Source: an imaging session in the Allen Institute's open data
# A motor cortex neuron that earned water by doing what it did at rest

For sixteen minutes, one neuron in a mouse's motor cortex controlled the animal's water supply. It won 84% of the trials, and its activity nearly tripled along the way. That looks like a cell being trained. But this neuron was less active early in the task than before the task began, and its resting activity alone would have won just as often. Much of its growth came between trials, while the surrounding population was also drifting back towards its resting pattern.

Its neighbours were far from indifferent to the task. Small, coordinated ensembles marked waiting, the arrival of the spout, drinking and the end of drinking. Two almost separate sets of cells accompanied licking with and without water. The local circuit followed each trial in detail, while the one cell that decided the outcome kept largely to its own schedule.

## The circuit and the experiment

Excitatory neurons in layer 2/3 of motor cortex receive sensory, thalamic and frontal input, excite one another, and drive the layer 5 cells that carry the area's output. A brain-computer interface gives one of them a direct effect on the world. In a larger study of this task, mice raised the activity of the chosen cell within tens of trials, most other cells changed little, and local connections changed too (Daie and colleagues, 2026, bioRxiv preprint). That study deliberately chose cells that were already active and responded little to the start of a trial. The cell here was probably picked in the same way.

Here, 518 neurons were imaged 30 times a second, 150 micrometres below the surface of primary motor cortex, in a field about 0.8 mm wide. The mouse was a head-fixed, 14-week-old female whose excitatory cells made the calcium indicator GCaMP6s, which brightens when a cell fires. Her earlier experience with the task is not recorded. About four minutes of rest came before the task and nearly five after it. The first rest closely followed 22 minutes in which small groups of cells were stimulated with light.

Each trial began with the water spout withdrawing 6 mm, followed 0.2 s later by a sound, the cue. Whenever the chosen cell, the "conditioned neuron", brightened past a threshold, the spout stepped closer, with a lag of about 0.1 s. If it arrived within ten seconds, a lick released water. After a reward, the neuron had to go quiet, and the next cue came 1.5 s after that. Licks are the only movements available here.

## 1. The neuron's resting bursts were enough to win

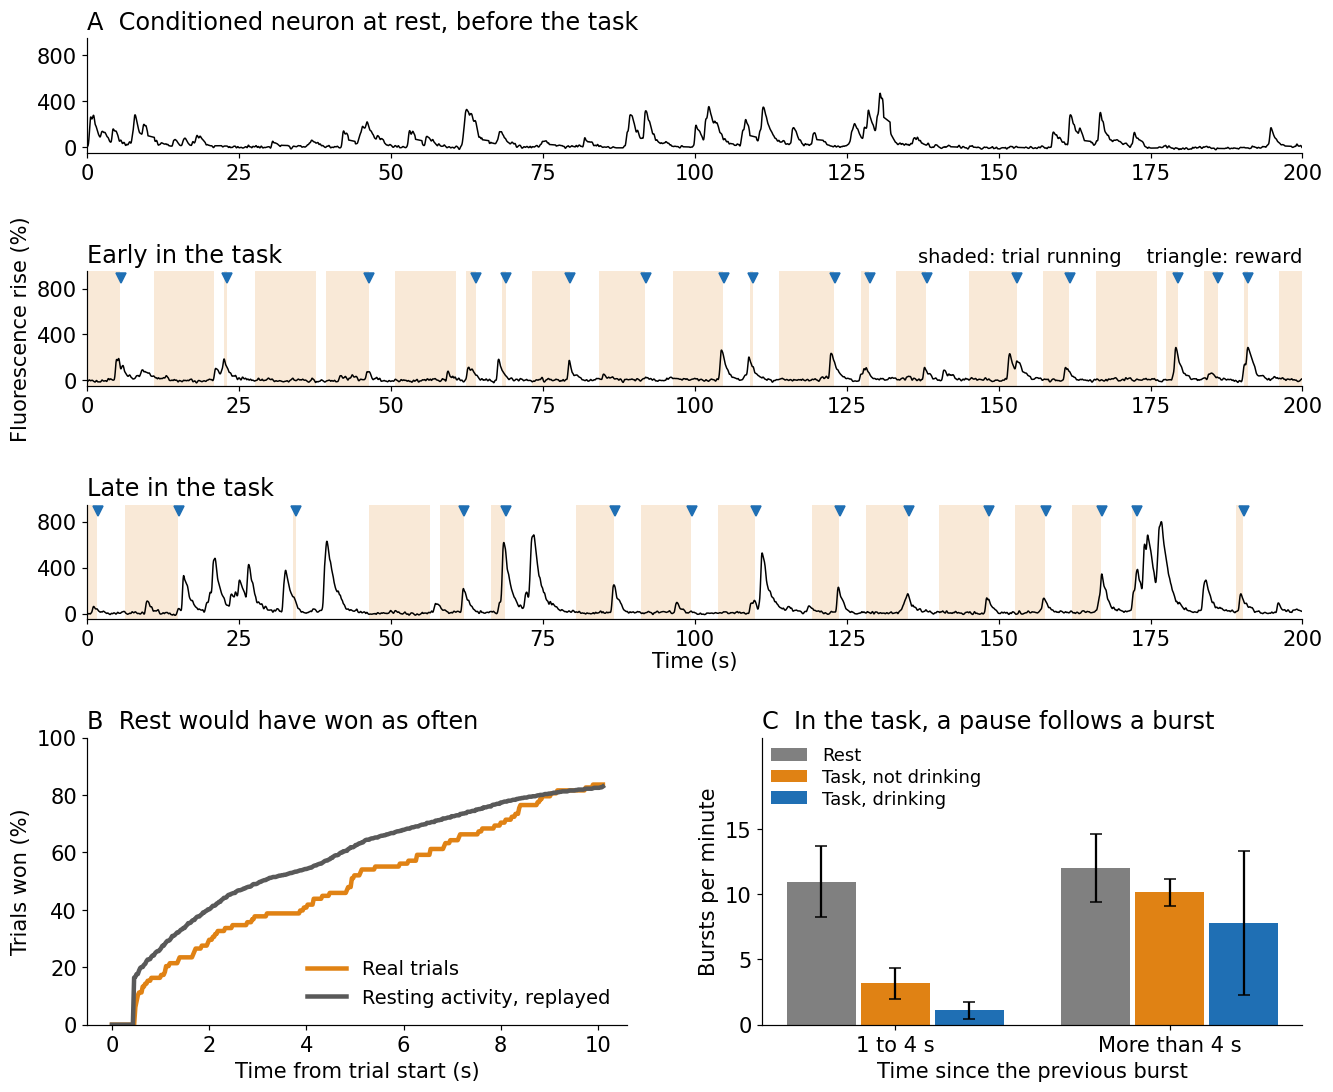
The conditioned neuron fired in distinct bursts, counted here when fluorescence rose by at least 60% (panel A). A typical burst tripled its brightness, peaked in 0.4 s and fell by half in another 0.8 s. One was usually enough to bring the spout home, about 0.6 s after it began. Of the 82 wins in 98 completed trials, 72 had a burst under way in the final second. In the other ten, smaller fluctuations and probably some measurement noise finished the job.

The cell needed no task to do this. It produced 8.9 bursts per minute in the first rest period and 10.2 in the second, against 6.4 across the task and 7.4 while a trial was running. The last figure is not reliably different from rest.

Its resting activity can be played through the spout's control rule, in a reconstruction that gets 94 of the 98 real outcomes right. The resting neuron would have won 83% of trials, against the real 84% (panel B). It would have been no slower, with half of the trials won by 3.1 s, against 4.9 s in reality. The rest period was short, so the true resting success rate could lie anywhere from about 68% to 98%.

A cell that bursts every seven seconds or so will usually burst within a ten-second window. High success in this session is therefore no evidence of control. Control would still have paid, since a burst at every cue would have more than doubled the flow of water.

## 2. In the task the neuron paused after bursting, and the cue did not start it

At rest, 47% of bursts were followed by another within four seconds, about what random timing would give. In the task only 11% were, against about 35% expected by chance. From one to four seconds after a burst, the resting cell burst 11 times per minute. In the task it managed only 3.2, even when the mouse was not drinking. After four seconds it was back to 10, close to the resting 12 (panel C; error bars show counting error).

The neuron was quietest during drinking, with five bursts in 216 s, or 1.4 per minute. But bursts are what brought the water, so 92% of drinking time fell within four seconds of one. Drinking may have deepened the pause, from 3.2 to 1.1 bursts per minute, although that comparison rests on only ten bursts (p = 0.12).

The cue did not excite the cell, as expected if it was chosen for that. It burst 5.8 times per minute in the first four seconds of a trial and 11.4 times per minute when a trial dragged on longer. Seventeen trials were won in under a second, which looks like a quick response. In 16 of them, however, the burst had begun before the cue.

There is one hint of timing. The last half second before the cue held 14 bursts, a rate of 17 per minute. The cue usually came a predictable 4.3 s after a reward, so this could be anticipation. It could also be a rebound from the pause or, for the latest of these bursts, a response to the spout withdrawing.

The pause was absent at rest, so simple fatigue of the cell is unlikely. In mouse motor cortex, movement damps the slow voltage swings of quiet wakefulness, and layer 5 cells that receive no extra excitation then fire less. The swings shrink in layer 2/3 as well, although average firing there was unchanged (Schiemann and colleagues, 2015, Cell Reports). My guess is that the conditioned neuron rides on such swings and loses them when the mouse reacts to the spout. Local inhibition would have the same effect, but inhibitory cells were not visible here.

## 3. The neighbours divided each trial into four parts

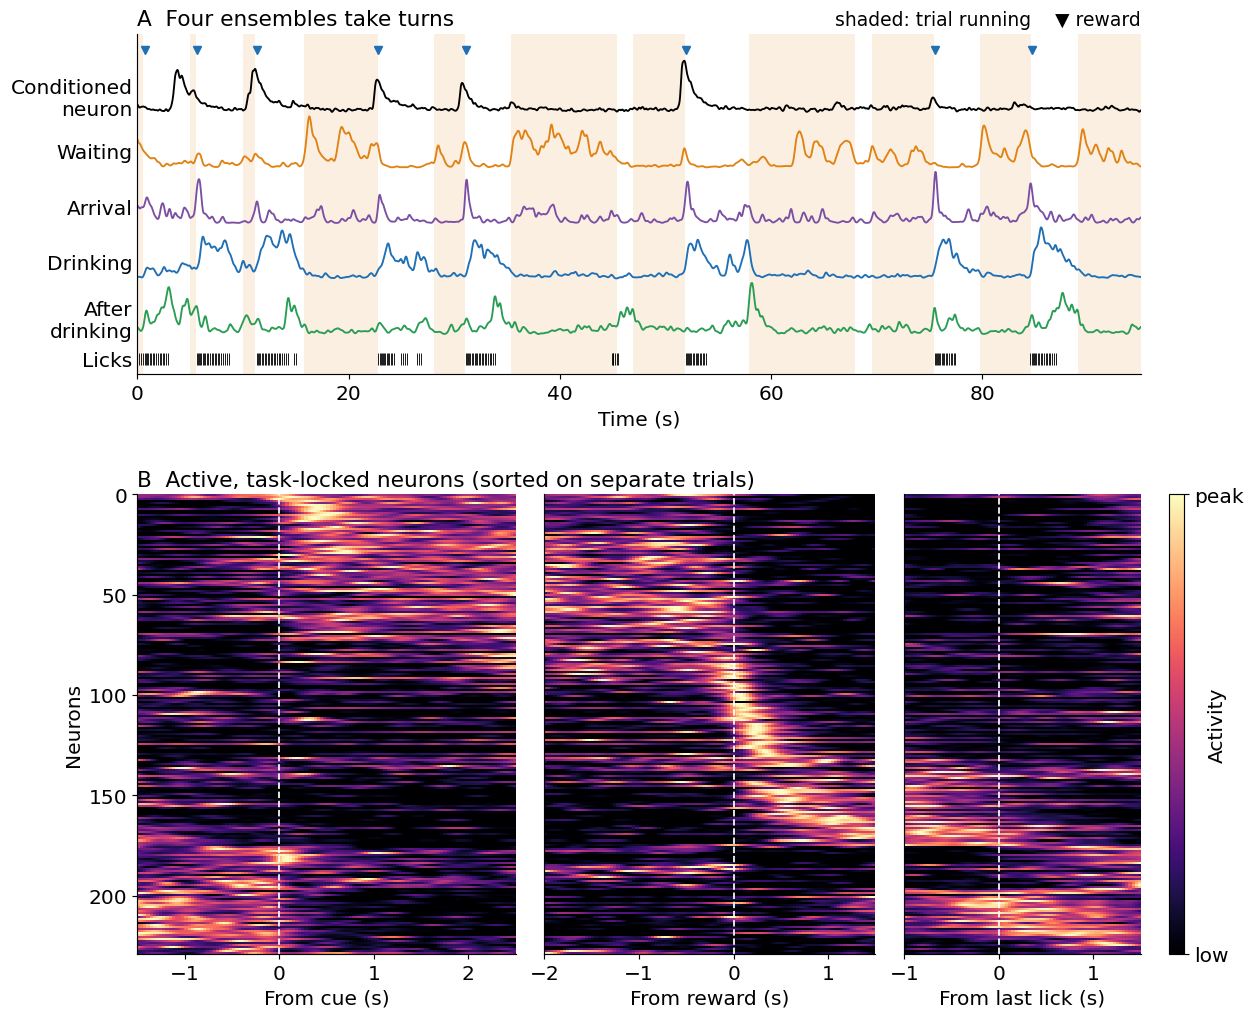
Of the 518 neurons, 268 were active in the task, meaning that they gave at least one clear calcium transient per minute. Of these, 229 (85%) were tied to a phase of the trial, by a test that 1% would pass by chance (panel B). Depending on where the boundaries are drawn, about 55 to 80 preferred the wait for the spout, 50 to 70 its arrival, 30 to 40 drinking and 55 the interval after drinking. The preferred phase was the same in odd and even trials for 88% of them. Glow from surrounding fibres does not explain this, since 226 remained tied to the trial when that background was removed more strictly.

Each phase had a core ensemble of cells that rose and fell together (panel A). A waiting ensemble of 26 cells began to rise as the spout withdrew, before the cue had sounded, and peaked about 0.3 s after the cue. It stayed on while the spout was away, at about eight times its level during drinking, and fell sharply within 0.1 s of reward. An arrival ensemble of six cells gave a pulse 0.4 s wide, peaking just after the first lick. A drinking ensemble of 28 cells peaked at 0.9 s and lasted through the bout, typically 2.5 s of licking at seven licks a second. A last ensemble of 15 cells peaked at the final lick.

The handovers followed the animal's situation, whether the wait lasted one second or ten, so this was not a sequence that the cortex ran on its own clock. The cells may follow what the body is doing and sensing, or help to command those movements. Either way, one cell's burst moves the spout, and the spout's arrival switches the state of much of the surrounding circuit.

## 4. The waiting ensemble did nothing measurable to bring the water

The waiting ensemble is the obvious candidate for the mouse's attempt to move the spout. It worked in irregular pulses about a second long, as repeated efforts might. Yet it was just as active in failed trials as in successful ones. Among 62 trials lasting more than three seconds, its activity in roughly the first two seconds said nothing about how long the trial would take (correlation −0.06).

If anything, the conditioned neuron fired in the ensemble's lulls. When waiting time was split into thirds by how active the ensemble had just been, 24 bursts began in the quietest third, 16 in the middle third and 15 in the busiest. This trend could be chance (p = 0.08), but it gives no support to the idea that these cells drove the bursts.

The conditioned neuron had no close partner elsewhere in the field either. Its strongest correlation with any other cell during the task was 0.23. All the other cells together predicted at most about a tenth of its moment-to-moment variation in held-out stretches of the recording. That is below the 15% of a typical active cell, and far below the 50% or more of the best-predicted tenth. The population gave no better warning of a coming burst than did the stage of the task and the time since the last one.

My guess is that the waiting cells reflect a posture, a fidget or an expectation that the mouse brings to every trial. Because water usually followed anyway, such a habit would be rewarded without being useful.

## 5. Licks with and without water used different cells

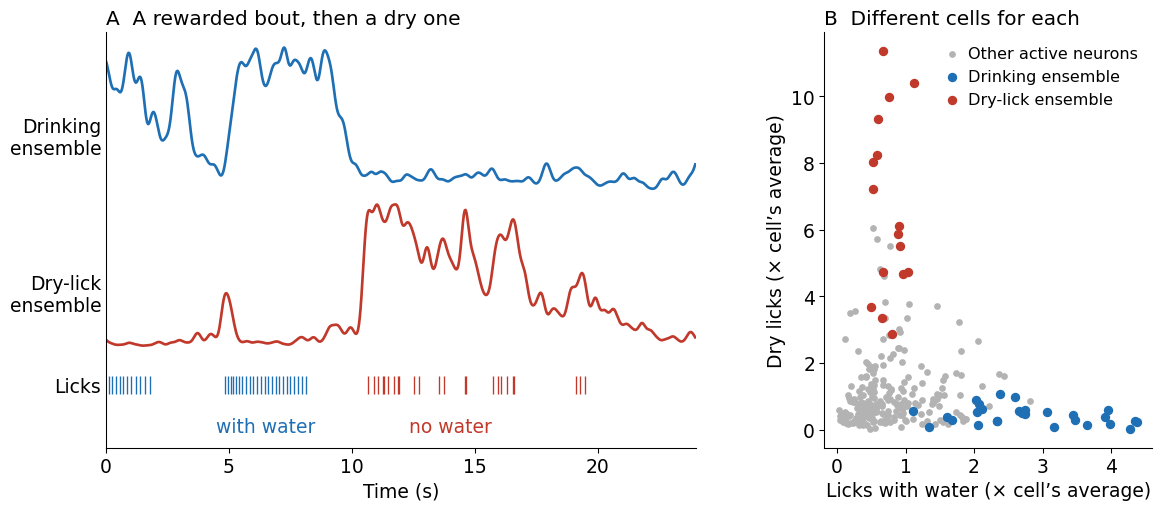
On seven occasions the mouse licked a spout that had come most of the way but was not yet armed to give water. These 57 dry licks, most of them from three trials, form a small natural experiment.

The drinking ensemble almost ignored them. Relative to waiting without licks, its activity rose about eightfold during licks with water but only 1.4-fold during dry licks, and all 28 cells preferred water. The ensemble stayed quiet even in long dry bouts, so it was not simply slow to start.

A separate ensemble of 16 cells did the reverse. It rose about ninefold during dry licks and only 1.1-fold during established drinking, and all 16 cells preferred the dry licks. Cells chosen from six of the episodes responded in the seventh every time, by roughly 7- to 13-fold. The ensemble also gave a brief pulse at the very start of rewarded bouts, peaking about 0.1 s before the rewarded lick, then fell silent. The cells that normally marked the end of drinking rose about sixfold during dry licks as well, as they might if they respond to an empty spout.

So few of the strongly lick-related cells signalled licking as such. One possibility is that the circuit separates reaching for a target with the tongue from taking in and swallowing water. Another is that it reports outcome: water found or water missing. The dry spout was also slightly farther away and the licks were less regular, so the movements themselves probably differed. The pulse before the rewarded lick makes me favour reaching over an error signal, but that is a guess.

## 6. The ensembles dissolved at rest, and half the cells were nearly silent

Coordination in this circuit was confined to small groups. The average pair of active cells had a correlation of only 0.01. Groups picked out in the first half of the task kept average correlations of 0.16 to 0.29 in the second half. At rest, those same groups fell to between −0.01 and 0.04. They are unlikely to be single neurons counted several times, since fewer than 3% of the cells had any partner correlated above 0.8.

For the drinking cells, this could just mean that they had little to do at rest. The waiting cells are more telling. They still gave six transients per minute at rest, against nine in the task. But their correlation was 0.03 at rest and 0.20 within the waiting periods alone. A group held together mainly by its own connections might be expected to ignite together spontaneously. These cells did not, which suggests a shared input present only in the task, perhaps tied to a movement.

Around the ensembles lay many quiet cells. The median neuron gave 1.2 transients per minute, and the busiest tenth produced 41% of all transients. Nearly half of the cells, 250, gave fewer than one per minute, and roughly a tenth gave none in the task; a stricter definition of a transient raises both shares.

The overall rate changed little, from 2.5 transients per cell per minute before the task to 2.8 during it and 2.2 afterwards. The task mainly changed which cells fired and when, as expected if local inhibition holds the total in check. Single spikes were probably often missed, so these rates are lower bounds on firing.

## 7. The neuron grew as the circuit drifted back towards rest

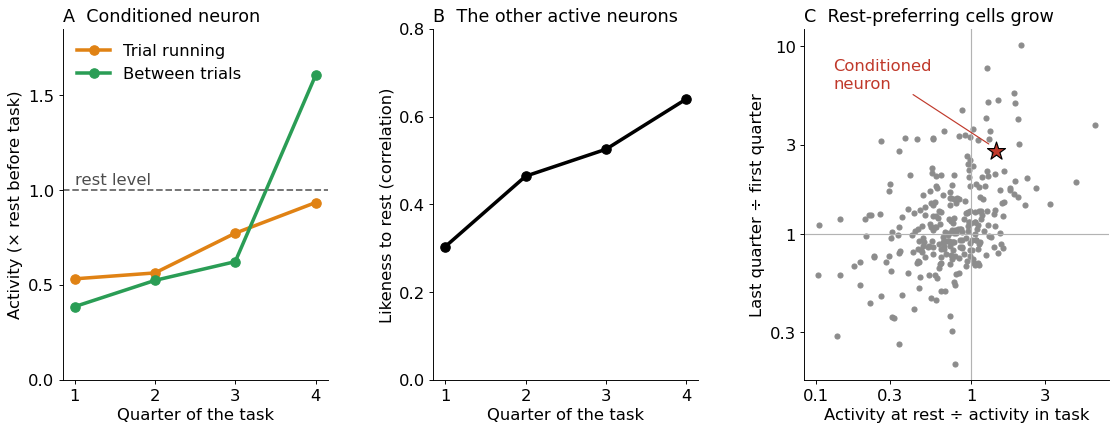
From the first quarter of the task to the last, the conditioned neuron's activity rose 2.8-fold, while the median active cell rose 1.1-fold. Only 24 of the other 267 active cells grew more. Taken alone, this is the selective increase that the task is known for.

Its timing fits that reading poorly. During trials, the neuron climbed from about half its resting activity to about the resting level. Between trials it rose fourfold, to 1.6 times rest (panel A), although the rules favour this, since bursts end trials and prolong the intervals. Nine of its eleven largest bursts came in the last three minutes or so, mostly outside trials, and without them the overall rise was only 1.4-fold. Late activity was costly, because the next trial had to wait for it to end. Such delays added 53 s over the last 23 trials, against 18 s over the first 75. Rewards per minute rose from 5.0 in the first quarter to 6.0 in the third, then fell to 4.7.

The neuron also had company. The pattern of which cells were busy and which were quiet grew steadily more like the pattern at rest before the task, with the correlation rising from 0.30 to 0.64 (panel B). This held after allowing for the longer idle periods late in the task. The 76 other cells that preferred rest grew by a median of about 40%, while the 191 that preferred the task grew by 1% (panel C).

Cells whose baseline brightened tended to grow (correlation 0.4), so a slow shift of focus may contribute. But the conditioned neuron's baseline changed by only 5%, and a link between rest preference and growth remained among cells with stable baselines. Meanwhile, drinking bouts shortened from 2.7 s to 1.8 s. My guess is that thirst or engagement waned and released cells that the task had held down.

Some results do favour learning. Success rose from 37 of the first 49 trials to 45 of the last 49 (p = 0.05), although the later activity would have won about 90% even with trials started at random moments. The spout was made a third less responsive for the final 22 trials, and the neuron still won 21, where its resting activity would have won about 79%. That change came just as the last quarter began, and most of the neuron's growth followed it, whereas the population had been drifting all along. The neuron was also 1.5 times as active in the final rest as in the first, while the typical cell barely changed, although roughly one cell in ten gained more and the focus was less steady by then. A cell-specific gain, perhaps prompted by the harder task, may thus sit on top of the change in state.

## What this session suggests

In this one mouse, layer 2/3 held cells that the task recruited and cells that it held down, and the spout was wired to one of the second kind. Rising activity and improving success could then follow from the circuit returning towards rest, with or without any change at that cell's synapses. This session cannot separate the two, though measurements of pupil size and body movement would help. It does show that a conditioned neuron's progress has to be judged against its own resting behaviour, and against the neighbours that share its preference for rest.

